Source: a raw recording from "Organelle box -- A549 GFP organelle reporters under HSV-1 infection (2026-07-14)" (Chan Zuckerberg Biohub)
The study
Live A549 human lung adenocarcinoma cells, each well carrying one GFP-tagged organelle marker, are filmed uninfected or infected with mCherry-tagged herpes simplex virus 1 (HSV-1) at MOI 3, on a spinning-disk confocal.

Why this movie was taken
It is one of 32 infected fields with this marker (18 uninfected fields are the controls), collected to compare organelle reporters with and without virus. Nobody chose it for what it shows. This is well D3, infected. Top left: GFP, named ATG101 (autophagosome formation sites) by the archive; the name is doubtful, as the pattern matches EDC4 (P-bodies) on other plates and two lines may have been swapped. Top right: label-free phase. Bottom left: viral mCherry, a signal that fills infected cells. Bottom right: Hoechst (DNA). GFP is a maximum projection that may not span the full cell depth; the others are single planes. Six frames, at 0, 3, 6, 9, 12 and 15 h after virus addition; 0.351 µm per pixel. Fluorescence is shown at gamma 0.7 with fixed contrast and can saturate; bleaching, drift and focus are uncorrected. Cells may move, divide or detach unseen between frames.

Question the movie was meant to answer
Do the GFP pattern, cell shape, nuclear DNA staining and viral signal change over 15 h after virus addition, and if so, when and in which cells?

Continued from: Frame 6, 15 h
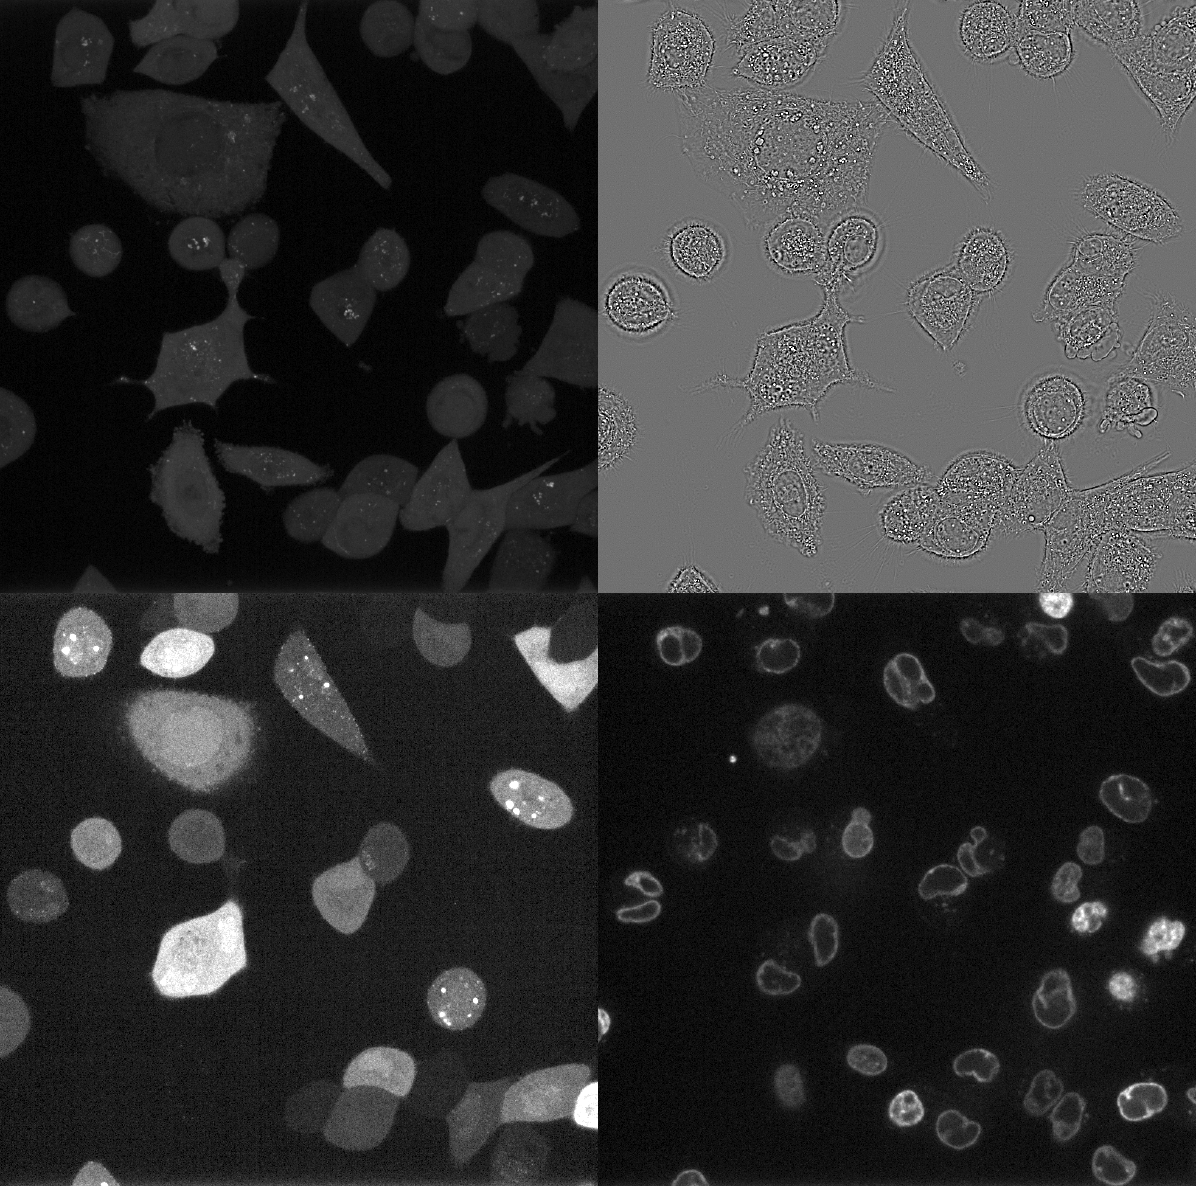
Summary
In other work, HSV-1 genomes enter the nucleus, viral genes switch on, and replication compartments push host chromatin outward (PMC5378911). This sequence fits the movie, though each cell ran it on its own schedule. At 0 h the cells were spread and their nuclei finely textured. By 3 h many had retracted, before any viral mCherry was detectable. mCherry appeared in about three cells by 6 h, a dozen by 9 h, twenty by 12 h and nearly thirty by 15 h. Nuclei of most positive cells developed dim interiors and sharp Hoechst rims, probably from chromatin displacement. A few mCherry foci lay at one nucleus by 9 h; at 12 h several cells had nuclear foci, and by 15 h these were generally fewer and larger. Rounding became common by 9 h, but some positive cells stayed flat or respread. GFP puncta persisted while the diffuse reporter lost about 40%. One mCherry-negative cell with a very bright nucleus apparently divided with a chromatin bridge and one daughter blebbed; another negative cell shrank and blebbed by 15 h, so visible damage did not simply follow detectable viral expression.

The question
Largely yes. Viral signal rises from 6 h, unevenly between cells, and gains clear nuclear structure at 12 and 15 h. Nuclear staining changes from 6 h: strong rims reach about 70% of in-focus nuclei by 15 h but stay below 10% in three uninfected fields, and some precede detectable mCherry. The smoother nuclei at 3 h are suggestive only. Shape changes from 3 h in cells with and without mCherry. The area covered by cells falls from about 60% to 35%, while uninfected fields fill in and round up little except to divide, so retraction belongs to the infected wells even where mCherry is not seen. Other infected fields in this well and another behave alike.

The GFP pattern answers least clearly. Early loss of visible puncta also occurs without virus. The diffuse reporter's decline does not: uninfected fields on the same schedule show little net loss, so bleaching alone is a poor explanation. It dims equally in mCherry-positive and negative cells. The virion's host-shutoff nuclease arrives with the particle and destroys host mRNA at once (PMC7925104), so lost resynthesis is a plausible guess. Undetectable mCherry does not prove a cell uninfected, three-hour gaps hide transitions, and the marker's identity remains doubtful.

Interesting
1. Viral bodies do not track total mCherry. Dim cells formed discrete bodies while brighter ones stayed diffuse at 12 and 15 h. This could mean a distinct assembly stage, condensation or tag aggregation; some tagged versions of the capsid protein VP26 aggregate in nuclei (PMC3432071), but the tag here is unknown. The pattern is clear, its cause is not. Test by identifying the tagged protein, staining ICP8 and capsids, and filming every few minutes with photobleaching recovery.

2. The GFP marker formed transient threads in the giant cell at 9 h and in the spindle at 12 h, then blobs or scattered puncta, and tight clusters in other positive cells by 15 h. Similar threads appear in another infected field of this well and none were seen in two uninfected fields. The marker might be gathering along a filament or membrane system and then at a juxtanuclear centre. Confidence is low to moderate, since few cells show it and baseline cells also clustered puncta. Test with verified ATG101 or EDC4, microtubule, membrane and centrosome labels, and frequent imaging.

3. Several Hoechst-bright nuclei belonged to cells without detectable mCherry through 12 h; one divided abnormally and another's cell later blebbed. High DNA content would suit late cell-cycle cells, which in other work are less likely to start HSV-1 expression, and most dividing cells show no further viral expression after mitosis (PMC5676043). Poor dye efflux or prior damage could also explain it. The association rests on few cells. Test with DNA-content and cell-cycle reporters, a viability dye and viral genome labelling.

